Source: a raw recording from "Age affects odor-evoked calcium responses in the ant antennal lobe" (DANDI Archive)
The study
The authors image calcium in the antennal lobe of living clonal raider ants (Ooceraea biroi) given general odorants, alarm pheromones or paraffin oil solvent, and ask whether odour coding differs between ants about two weeks old (nurse-like) and about two months old (forager-like).

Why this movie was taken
It is one of many recordings covering odours, two concentrations and two ages, not chosen for what it shows. This is a 60-day-old worker (clonal line B; ie1-DsRed, ObirOrco-QF2, 15xQUAS-GCaMP6s) given 48% 4-methyl-3-heptanone, an alarm pheromone, triggered from 2.4 to 7.4 s. GCaMP6s reports calcium in Orco-positive olfactory sensory axons in the glomeruli of the right antennal lobe. Two-photon; 40 volumes, 1.21 s apart, 0 to 47.18 s; 0.385 µm per pixel. Up is lateral, right anterior, though the picture may be rotated or mirrored. Top row: mean of 4 planes 25-70 µm deep; bottom: 4 planes 85-130 µm deep. Left: fluorescence; right: dF/F against the first 3 volumes (dark grey none, brighter a rise, black a fall). Only 8 of 33 planes are used, so some glomeruli are missed. Planes are aligned in x and y only; depth shifts can cause flicker or mottling, and bleaching slow dimming.

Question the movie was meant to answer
Does calcium in the antennal lobe of this older ant change with the pheromone, and if so where, when and for how long?

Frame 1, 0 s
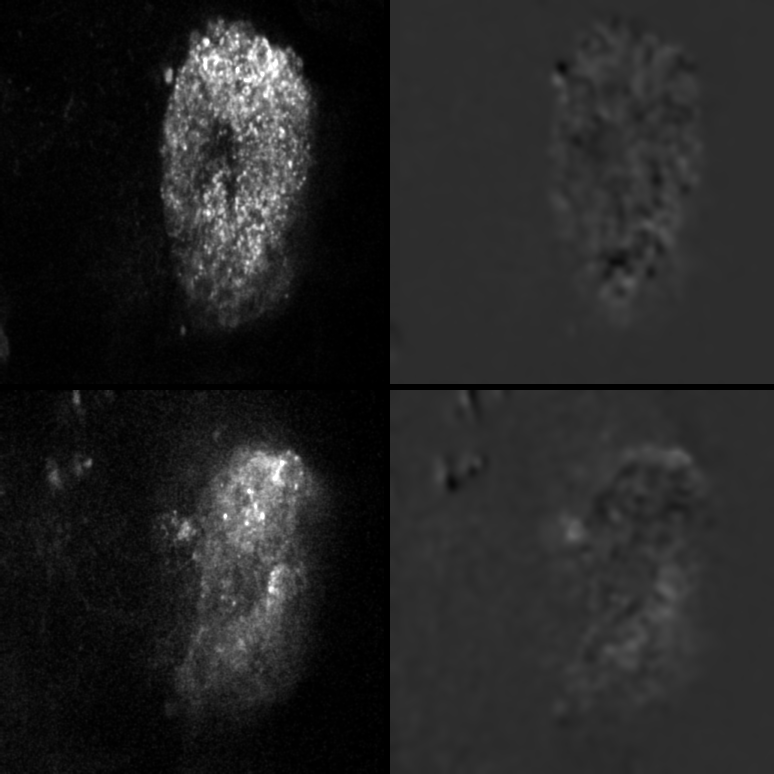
The olfactory sensory neurons of this worker are at rest, with 2.4 s to go before the odour is triggered. Their cell bodies sit in the antenna, and what is imaged here is their axon terminals in the antennal lobe. In insects, neurons sharing an odorant receptor generally converge on one glomerulus, where they contact projection neurons and local interneurons, neither of which is labelled here. Odorant binding opens the receptor-Orco cation channel, spikes travel to the terminals, and calcium enters to drive transmitter release; GCaMP6s reports that calcium with a lag. In earlier work on younger ants, alarm pheromones activated only a few glomeruli, so the test is whether this older ant shows a similarly restricted response.

Resting GCaMP6s fills the superficial lobe with densely packed, granular terminals around a dim core, probably neuropil poor in labelled axons. Deeper, the signal is patchier and strongest toward the lateral end. That brightness reflects indicator density as well as calcium, so it does not mark active glomeruli. The dF/F is nearly flat. Faint rises along the deep lobe's lateral and anterior margins, and in a small patch beside its posterior edge, fall within the baseline itself; slight tissue movement or weak spontaneous activity could explain them.

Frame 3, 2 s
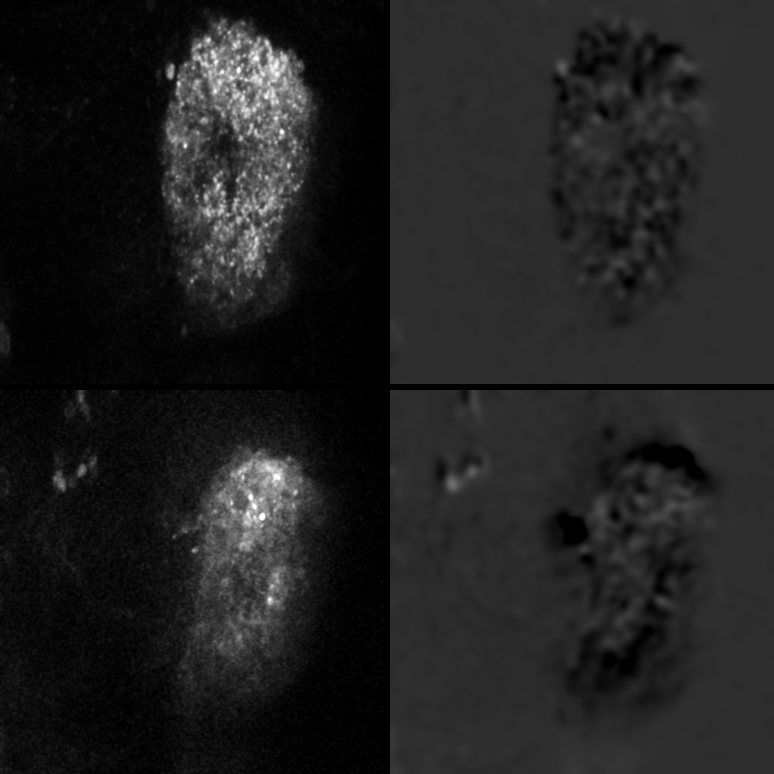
The antennal lobe appears to have moved in depth just as the odour was triggered, and no glomerulus shows a convincing calcium rise yet. Between 1 and 2 s the deep lobe lost its bright lateral rim, the small labelled patch on its posterior side nearly vanished, and its medial end dimmed, while labelled spots well posterior of the lobe brightened or shifted. The superficial terminals dimmed in a fine mottle without glomerular outlines. Calcium falling in the axons is a poor explanation, because GCaMP6s signals decay slowly and resting fluorescence would not normally disappear, with its structure, in one volume. More likely, different tissue entered the imaged planes, perhaps pushed by muscle contraction or haemolymph pressure; whether the stimulus provoked it cannot be told.

This volume belongs to the baseline, so the faint early rises at the lateral margin and posterior patch are largely the counterpart of this drop. If the lobe moves back, those places could brighten without any odour response.

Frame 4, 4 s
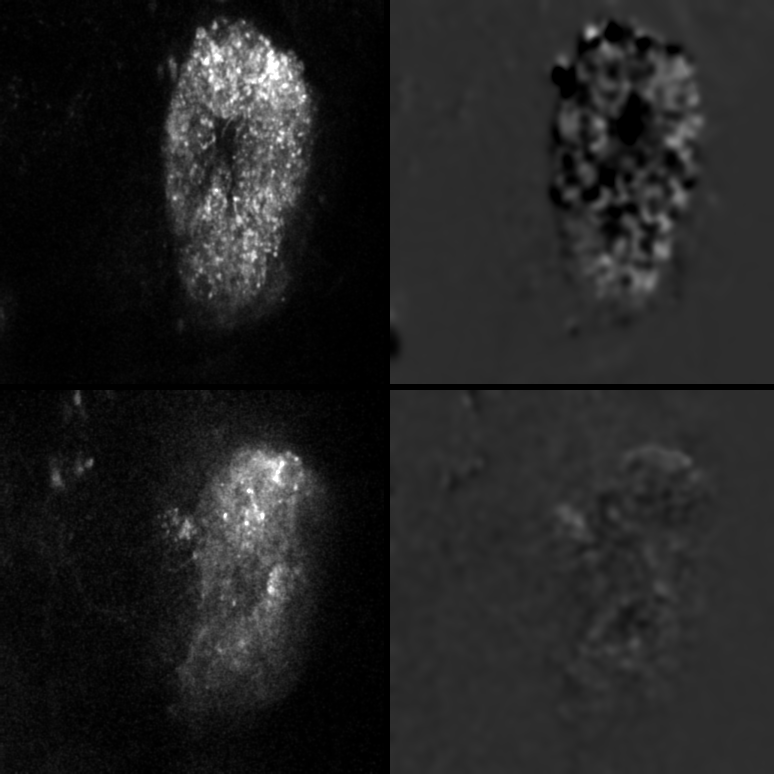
No glomerulus shows a clear calcium response about 1.2 s after the trigger; the lobe is still moving. The deep lobe has regained its lateral rim and the terminals beside its posterior edge, leaving dF/F almost flat. That supports the earlier reading: the tissue slipped out of the imaged depth and came back, so these small rises are recovery against a lowered baseline.

The superficial lobe has now changed more. Its sparsely labelled core is wider and darker, the labelled spot off its posterolateral edge has faded, and rises and falls lie side by side at the scale of single terminals. A different depth of tissue in these planes explains this better than calcium. The two depth ranges are scanned at different moments within a volume, so a brief movement could affect one and spare the other. Terminals along the anterior margin and medial end are brighter; an odour response there is possible, but would need to persist in a glomerular outline once the lobe settles.

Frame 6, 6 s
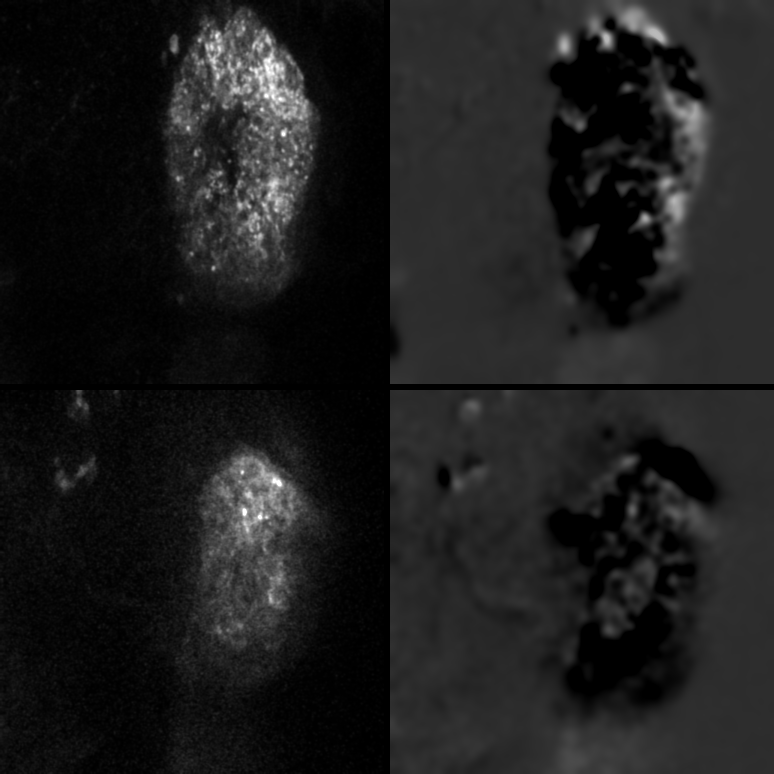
A small group of sensory axon terminals probably began responding to the pheromone, but a larger brain movement then hid them. At about 5 s, roughly 2.4 s after the trigger, a compact, rounded rise appeared midway along the deep lobe's anterior edge. It is the best candidate so far for a responding glomerulus: the superficial lobe had returned almost exactly to baseline, and the rest of the deep lobe looked much as before. The delay would fit odour delivery plus GCaMP6s lag. The superficial anterior and medial rises seen at 4 s had gone, so they were most likely movement.

By 6 s both depths have changed together: the deep lobe has lost its lateral rim, posterior patch and medial end, while the superficial lobe's tip has reshaped. Terminals cannot lose calcium that widely this fast, so tissue has shifted again. The candidate's disappearance therefore does not show that its response ended, and the new superficial anterior and deep central rises cannot yet count as odour responses.

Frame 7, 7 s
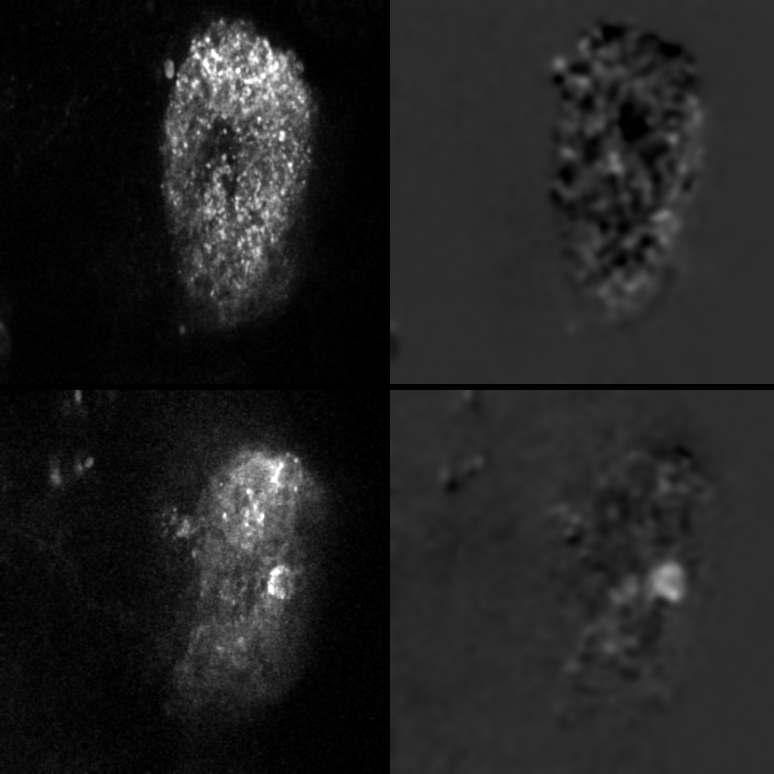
A glomerulus midway along the deep lobe's anterior edge is now clearly responding, so its sensory axons are probably firing and taking up calcium while the pheromone is still on, almost 5 s after the trigger. The lobe has slid back close to its baseline depth: the lateral rim and the terminals beside the posterior edge have returned with little dF/F. Against that calm surround, the 5 s candidate reappears in the same place, brighter and with a rounded outline. Slippage alone would be unlikely to brighten one glomerulus this strongly while its neighbours match baseline. GCaMP6s is brightest around its margin, which fits the peripheral sensory innervation of glomeruli known from other Hymenoptera.

A fainter rise just posterior to it may be a second glomerulus or residual displacement. The weak medial rises and the superficial lobe's fine mottle show no such outlines, so in these planes the response looks restricted, as reported in younger ants.

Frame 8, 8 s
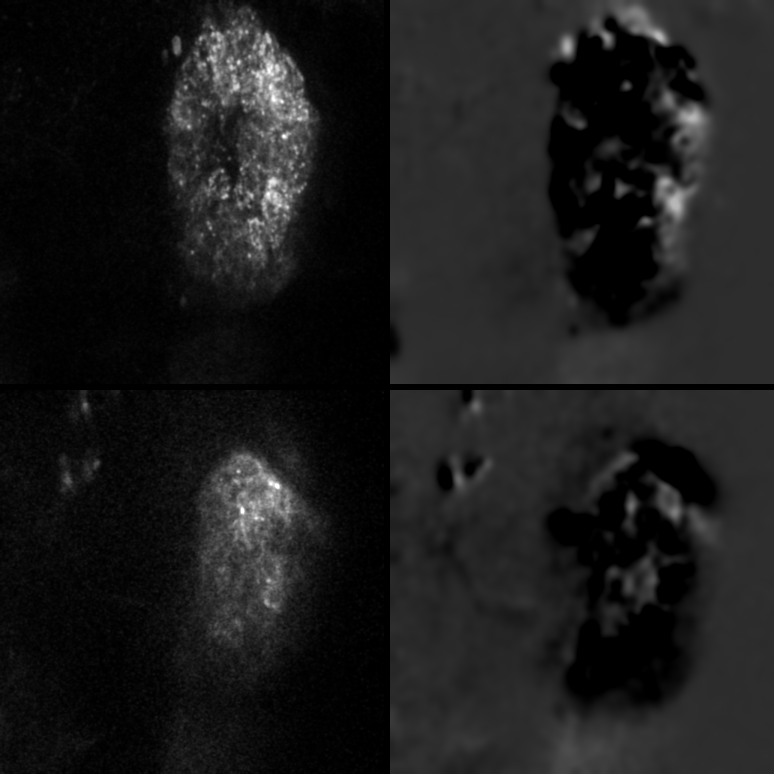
The brain has made its largest movement so far, about a second after the pheromone trigger ended, so this volume cannot show whether the glomerular response has stopped. The deep lobe has shrunk in outline, losing its lateral rim, posterior patch and medial end, and the superficial lobe has also lost terminals medially. Such broad, simultaneous loss fits displaced tissue, not inhibition or calcium clearance, which GCaMP6s would report more slowly.

The responding glomerulus has lost its rounded outline, leaving a narrow bright strip near its posterior side that could be its edge or a neighbour. Meanwhile, ring-like clusters of terminals stand out along the anterior superficial lobe, one almost directly above the glomerulus's previous position. Deeper tissue may have risen into both depth ranges, carrying part of the active glomerulus upward, but glomeruli with naturally dense label would look similar. Whether alarm pheromone provoked this movement is unknown. Only a return to baseline depth can reveal the response's duration.

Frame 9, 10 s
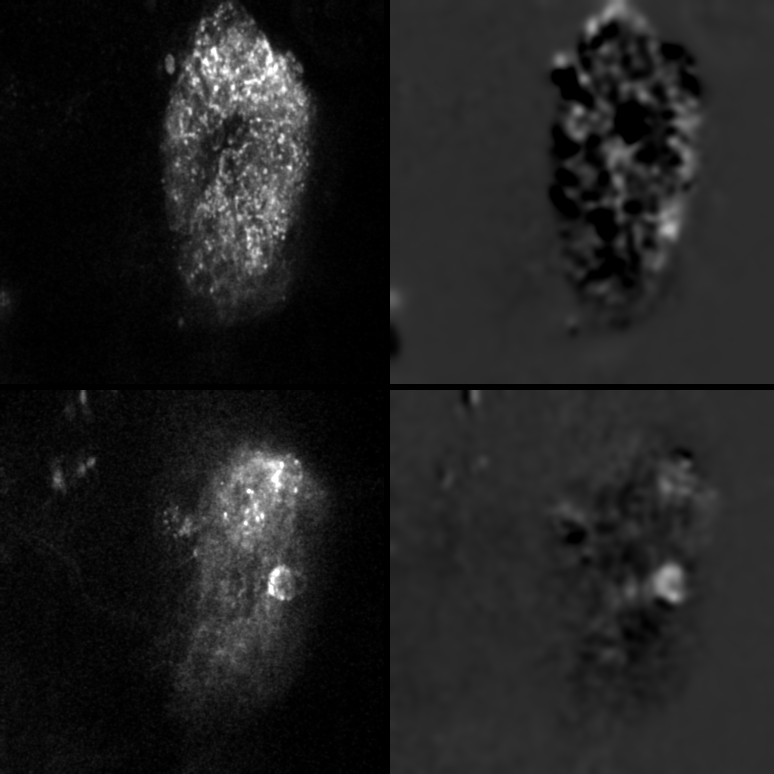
The responding glomerulus still holds raised calcium about 2 s after the trigger ended. The deep lobe has slid back near its baseline depth, regaining its full outline and posterior patch, and the glomerulus has reappeared midway along the anterior edge as a sharp ring of GCaMP6s-bright terminals. Its loss at 8 s was therefore movement, not the end of the response. The sensory axons may still be firing because pheromone lingers in the air stream or on the antenna, but slow GCaMP6s decay alone could keep terminals bright this long after firing slows.

The faint rise just posterior to it has also returned, slightly favouring a weak second glomerulus, though displacement remains possible. At the deep lobe's anterolateral shoulder, a rise beside a narrow loss looks more like shifted terminals. The superficial lobe is still mottled, and its ring-like clusters from 8 s have mostly gone; a bright anterior patch remains almost above the active glomerulus, perhaps its upper part or a neighbour.

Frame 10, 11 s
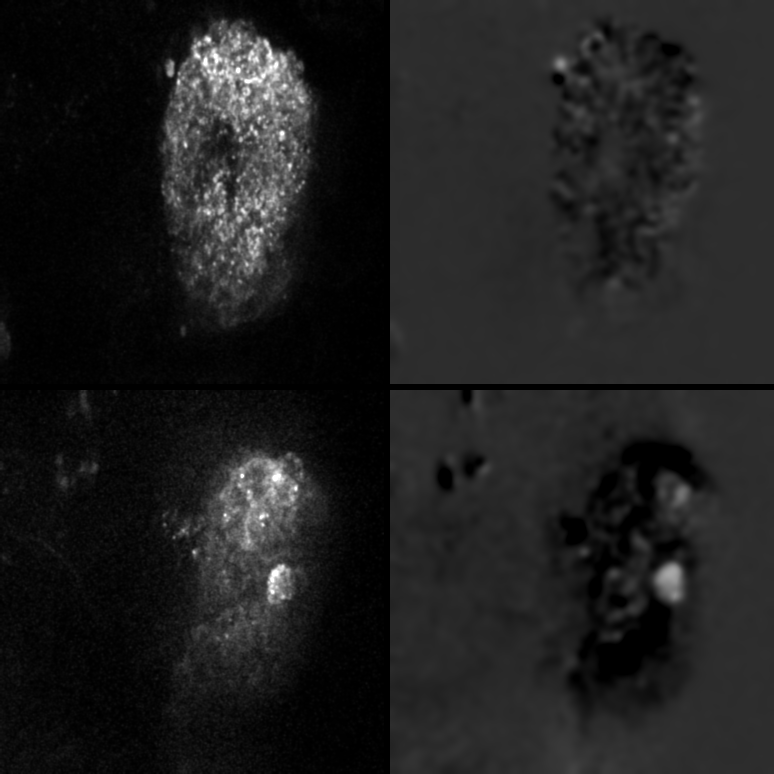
The responding glomerulus is still calcium-loaded about 3.5 s after the trigger ended, and its signal survives even as the deep lobe is displaced again. The lobe has lost its lateral rim, posterior terminals and much of its medial half, yet the glomerulus stands out as strongly as before. GCaMP6s now fills its profile instead of outlining a ring; the planes probably cut closer to its terminal-rich surface, so this need not mean more calcium. Lingering odour and slow indicator decay both remain possible.

The superficial lobe has returned almost to baseline, and its bright anterior patch has gone, so that patch was most likely displaced tissue rather than a separate response. Deeper, the weak rise just posterior to the glomerulus has broken into mottle, weakening the case for a responding neighbour. The anterolateral shoulder rise, which I put down to shifted terminals at 10 s, persists as a rounded patch within dimmed tissue and is now a tentative second candidate.

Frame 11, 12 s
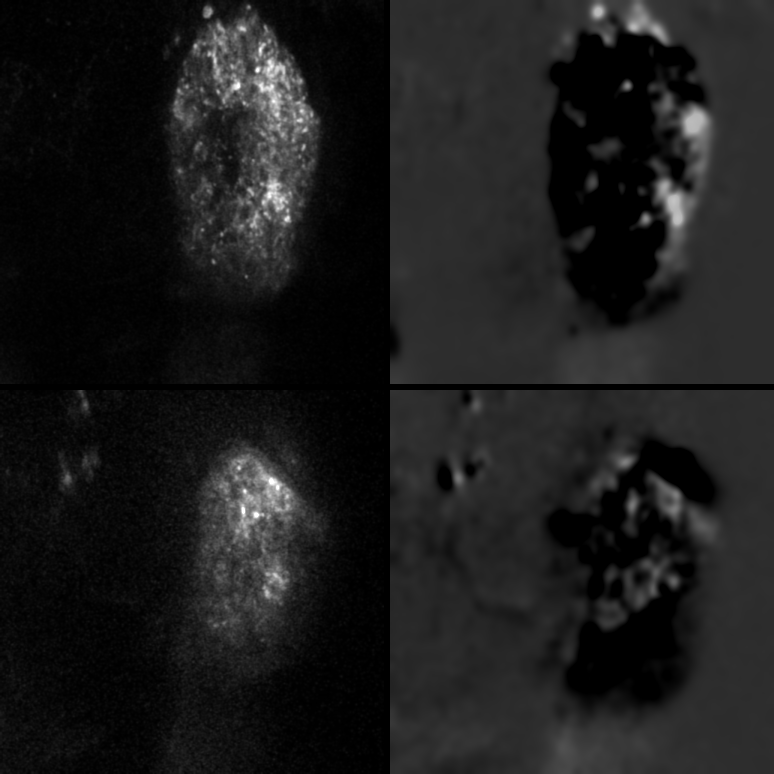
The whole antennal lobe has lurched, in the most disruptive movement so far, so this volume cannot show whether the response persists. At 11 s the superficial lobe matched baseline; one volume later its terminals are dimmer across the posterior and central lobe, while its anterior and lateral margins have brightened. Loss this broad and sudden fits tissue displaced both in depth and sideways, not calcium clearance or inhibition. The ant may have contracted head or antennal muscles, but whether the pheromone drove this is unknown.

The responding glomerulus has lost its solid profile, leaving only a patchy cluster of terminals near its former place. That is too abrupt for GCaMP6s decay. Of two strong superficial rises along the anterior margin, one lies almost directly above the glomerulus, so the upward shift suggested at 8 s may have carried part of it into shallower planes. Naturally bright tissue moving in would look similar.

The anterolateral shoulder candidate has not left the deep planes: its patch there is the brightest yet, just inside the lost lateral rim. A responding glomerulus lying mostly below the usual planes could produce this, but so could densely labelled tissue rising into them, so it remains only a candidate.

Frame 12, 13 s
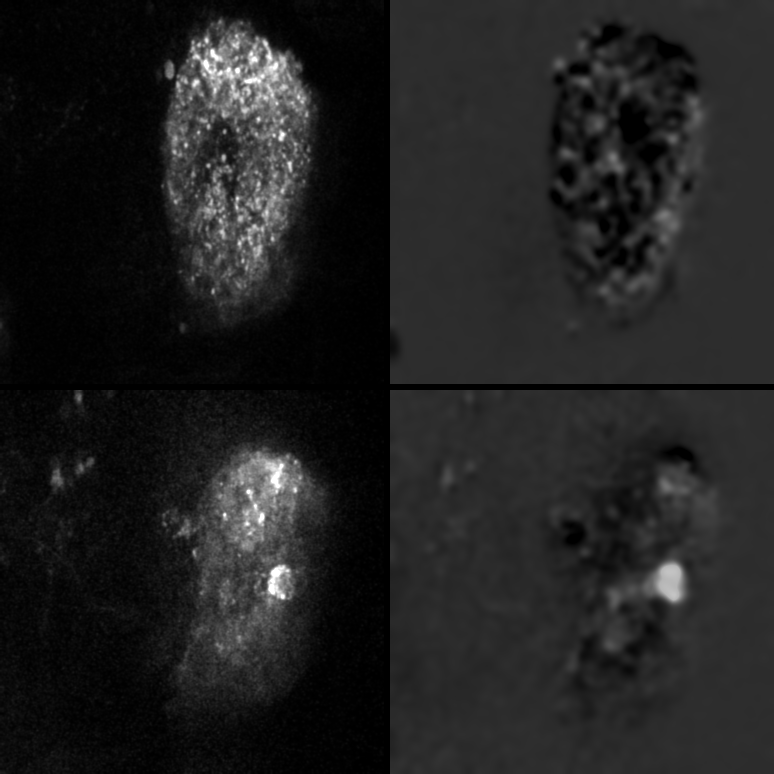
The responding glomerulus carries its strongest calcium signal yet, almost 6 s after the trigger ended. As the lobe slid back toward its baseline depth, the deep lobe regained its medial half and most of its lateral rim and posterior patch. The glomerulus returned in its usual place midway along the anterior edge, densely outlined by GCaMP6s-bright terminals, so its breakup at 12 s was movement. Averaged over its outline, dF/F is about 65%, against about 43% at 7 s while the pheromone was still on. GCaMP6s signals fall within about a second once calcium drops (PMC5138832), so indicator decay cannot explain a signal that has grown; lingering pheromone or continued axon firing probably does, although depth shifts make amplitudes approximate.

A faint band runs posteriorly from the glomerulus, where the weak neighbouring rise appeared earlier. It could be a second, weakly active glomerulus, axons supplying the first, or displaced tissue. The anterolateral shoulder rise is still present with the lobe nearly settled, but again beside a narrow loss, so neither a weak second response nor displacement can be excluded.

The strong superficial anterior rises have largely gone, leaving fine mottle, which supports their having been mainly shifted tissue.

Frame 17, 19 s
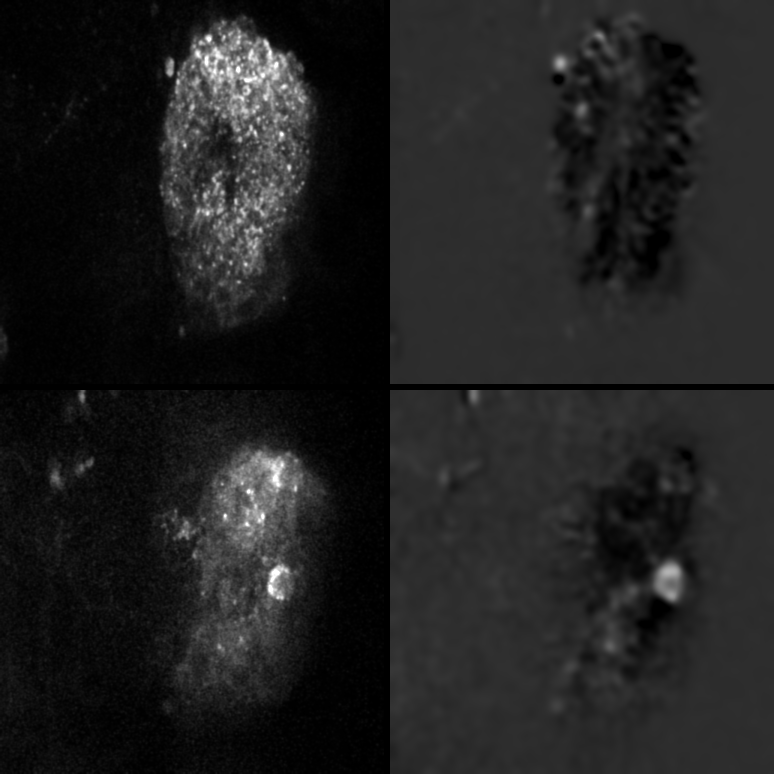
The responding glomerulus still holds raised calcium about 12 s after the trigger ended, though its signal has slipped from the peak at 13 s. The lobe made no large lurch over this interval, and mean dF/F in the glomerulus stepped down from about 65% to 40% while its outline stayed fixed midway along the anterior edge. Its GCaMP6s-bright rim remains, around a dimmer centre. Its fluorescence fell about 16%, but the surrounding lateral deep lobe lost about 8% too, so roughly half of the dimming is probably bleaching or slow depth drift. The rest may reflect waning axon firing as pheromone clears from the antenna or the receptors adapt. Indicator decay alone is too fast to explain so long a tail.

Elsewhere terminals mostly fell below baseline: the superficial lobe's mottle became a broad loss, strongest anteriorly, and the lateral half of the deep lobe darkened. Depth drift and bleaching are the likeliest causes; inhibition of resting axon calcium cannot be excluded. The anterolateral shoulder rise faded gradually without a lurch, which would fit a weak, brief second response as well as tissue drifting out of the planes. The band posterior to the glomerulus has become faint, scattered patches, so a second responder there remains unsupported.

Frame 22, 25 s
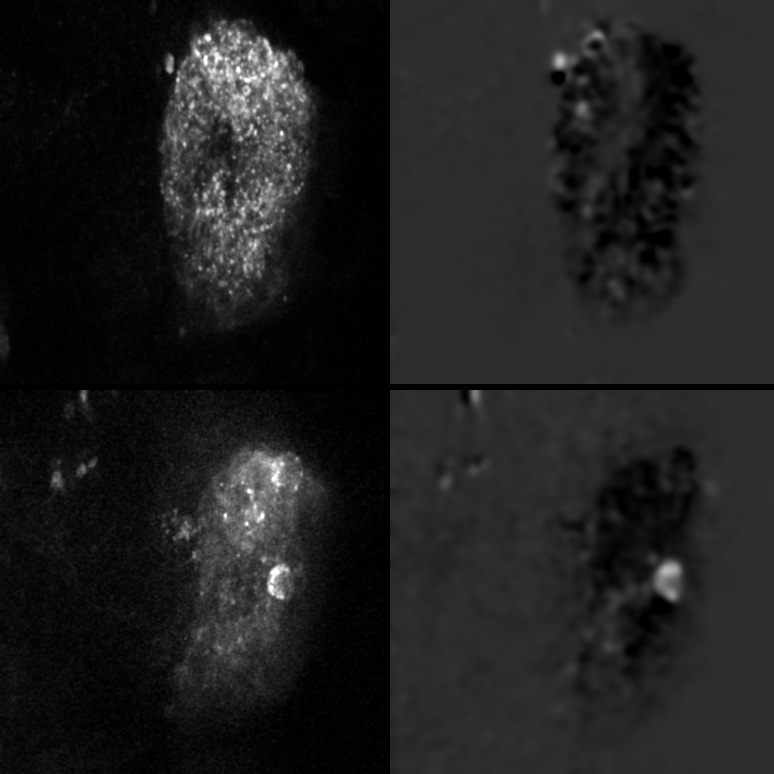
The responding glomerulus is still holding raised calcium about 18 s after the trigger ended. Its earlier decline has slowed almost to a plateau, with its bright GCaMP6s rim and position little changed across an interval without lurches. A tail this steady suggests its sensory axons are still being driven, probably by pheromone lingering on or around the antenna, or by receptors that stay active after exposure. Calcium clearing slowly from the terminals could contribute, and these terminals alone cannot separate the options.

The surrounding terminals remain below baseline, in the lateral deep lobe, just medial to the glomerulus, and across much of the superficial lobe. Inhibition of sensory terminals by local interneurons is known in *Drosophila*, but a loss this mottled and widespread fits depth drift plus bleaching better. The scattered medial rises have weakened further and never formed a stable outline, so the sampled planes still show only one convincing responder.

